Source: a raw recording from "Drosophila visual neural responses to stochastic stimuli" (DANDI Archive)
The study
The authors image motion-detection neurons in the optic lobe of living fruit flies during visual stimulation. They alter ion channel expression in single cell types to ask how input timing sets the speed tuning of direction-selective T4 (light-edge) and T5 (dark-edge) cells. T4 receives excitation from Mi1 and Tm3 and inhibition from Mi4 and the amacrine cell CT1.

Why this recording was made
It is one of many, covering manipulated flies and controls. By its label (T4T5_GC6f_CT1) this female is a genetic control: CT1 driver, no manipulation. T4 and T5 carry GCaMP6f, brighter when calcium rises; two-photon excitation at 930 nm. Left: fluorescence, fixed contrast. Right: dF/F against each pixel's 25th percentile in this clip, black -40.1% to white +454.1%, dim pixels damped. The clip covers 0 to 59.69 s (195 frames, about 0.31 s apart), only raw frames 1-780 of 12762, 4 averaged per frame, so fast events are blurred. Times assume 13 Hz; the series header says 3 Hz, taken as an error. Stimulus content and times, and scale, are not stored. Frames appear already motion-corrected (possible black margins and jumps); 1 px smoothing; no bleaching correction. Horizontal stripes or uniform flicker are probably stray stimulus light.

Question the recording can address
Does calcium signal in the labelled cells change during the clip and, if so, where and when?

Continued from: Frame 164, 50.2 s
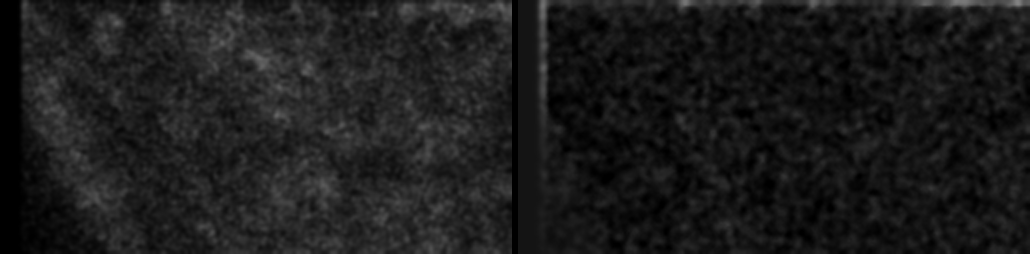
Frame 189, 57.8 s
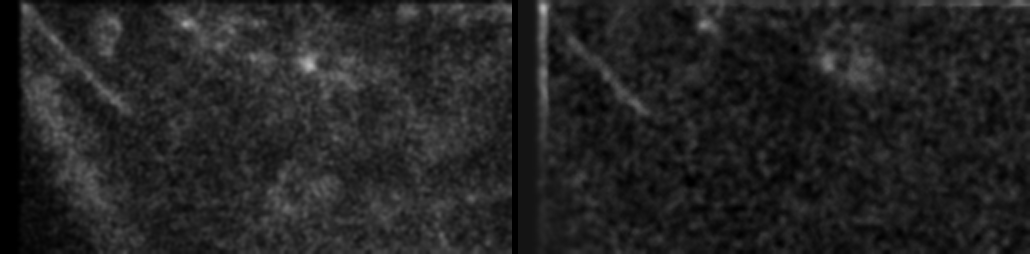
A punctum in the upper T4/T5 patch has a strong calcium rise. It climbs from 50.8 s to a peak at 51.4 s and is mostly down by 52.6 s, staying in place while the curved band and probable soma look the same. This is calcium entering one neurite and clearing from it. The same punctum was strongly active at 27.7 s, also a few seconds after the display light had faded, so its activity may be tied to the stimulus cycle.

From 53.2 s the upper curved band is raised for about four seconds, and a lower central arbor rises moderately from the same time. At 54.5 to 55.1 s a hooked fibre joins band and arbor, probably axons of the cells active at both ends. By 56.6 s the arbor is fading, a straight fibre has come up from the band's upper end, and a cluster in the upper patch brightens. Shared depolarization of connected columns fits this handover, and landmarks keep their structure, so movement through focus is less likely. At 57.8 s the fibre remains and a spot within the cluster is still gaining, while background light starts to rise again.

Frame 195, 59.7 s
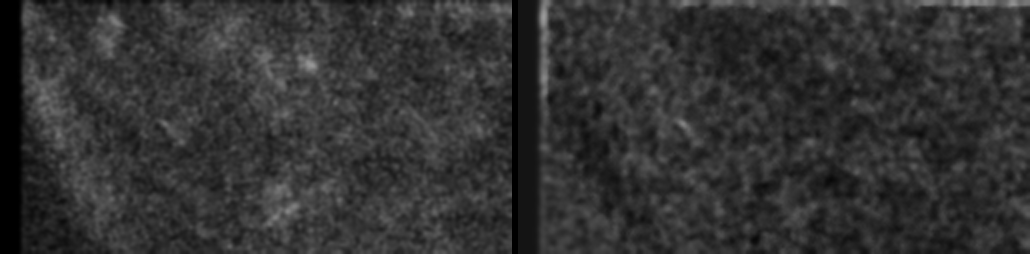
The upper T4/T5 patch begins to settle as the clip ends. The punctum there stays near its peak until 58.5 s and has fallen to about half by 59.7 s, in place, as calcium entry tapers off; its neighbour fades with it. It looks closer to baseline in the dF/F map because stray light is lifting everything around it. The straight fibre fades over the same second, as an axon of the same cells might, and the probable soma brightens modestly. A short fibre beyond the curved band appears at 59.7 s.

Display light has been rising since about 57 s and is near half its full level at 59 s. The pair of upper puncta and the spot beside it rose at the start of each of the three brightenings, near 8, 33 and 57 to 58 s, so these sites repeat with the stimulus cycle of about 24 s.

Across the clip, T4 and T5 show real, local calcium changes. Ordered waves ran one way at 11.4 to 12.9 and 24.0 to 25.2 s and the reverse way at 34.2 to 36.0 and 46.2 to 47.7 s, each while the light was changing. Moving edges are the probable cause, though the stimulus log is not stored.

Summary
T4 and T5 compare timed input from neighbouring points in the visual field. Preferred motion depolarizes them, calcium enters their neurites and GCaMP6f brightens. In this control fly, CT1 inhibition onto T4 should be normal. Four ordered waves of calcium cross the labelled tissue, each during a slow change of stray display light. As light rises, a strong wave runs from upper to lower arbors at 11.4 to 12.9 s, and a second runs the opposite way at 34.2 to 36.0 s. As light falls, weaker waves follow the same two paths at 24.0 to 25.2 and 46.2 to 47.7 s. The bright-phase waves pass through the curved band and the patches together, with fibres lighting up between them, and each site decays over a few tenths of a second. The band is probably medulla layer M10, where T4 dendrites lie, and the patches probably lobula plate. Other sites act locally: a lower central arbor from 42.5 to 45.5 s and an upper punctum at 27.7 and 51.4 s. Stray light rises from about 8 to 13, 34 to 38 and after 57 s, and falls from 21 to 25 and 46 to 50 s.

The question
Yes. Calcium changes clearly, mainly as waves through successive columns. Sites peak in order along the tissue and much of each pattern is kept as it dims. Landmarks outside the active columns stay stable during the waves, whereas a true movement at 2.2 s disturbs the whole field. Two other CT1-driver controls show waves with the same order and reversals at the same times, and a Mi1-driver control shows bursts then too, so a shared stimulus is the probable cause. The uniform haze is stray light: it appears equally outside labelled tissue. Without the stimulus log I cannot give the edges' direction in the world, and assignment to T4 or T5 rests on inference.

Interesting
First, rising light drives the curved band and the patches strongly, but falling light drives only the patches, at a fraction of the strength (about a quarter to a seventh in most patches). T4 prefers brightening and T5 dimming [PMC5582866], so the band may hold T4 dendrites alone and the patches both cell types. I am moderately confident. Labelling T4 and T5 separately and showing logged bright and dark edges would test it.

Second, some sites respond to one direction and not the other. A spot above the lower knot flares at 12.3 s but hardly changes when the wave reverses at 34 to 35 s, and the lower-edge cluster gives under a quarter of its first response. Direction selectivity is the natural reading, but each direction was seen only once. Repeated edges in four directions would test it.

Third, one arbor stays raised for about three seconds under steady light, and an upper punctum peaks a few seconds after each fade. Sustained or repeated depolarization could do this, driven by the display or spontaneous. Confidence that calcium is involved is high, but the cause is open. Comparing repeated stimulus cycles with darkness, with a calcium-insensitive red marker to track focus, would separate these.

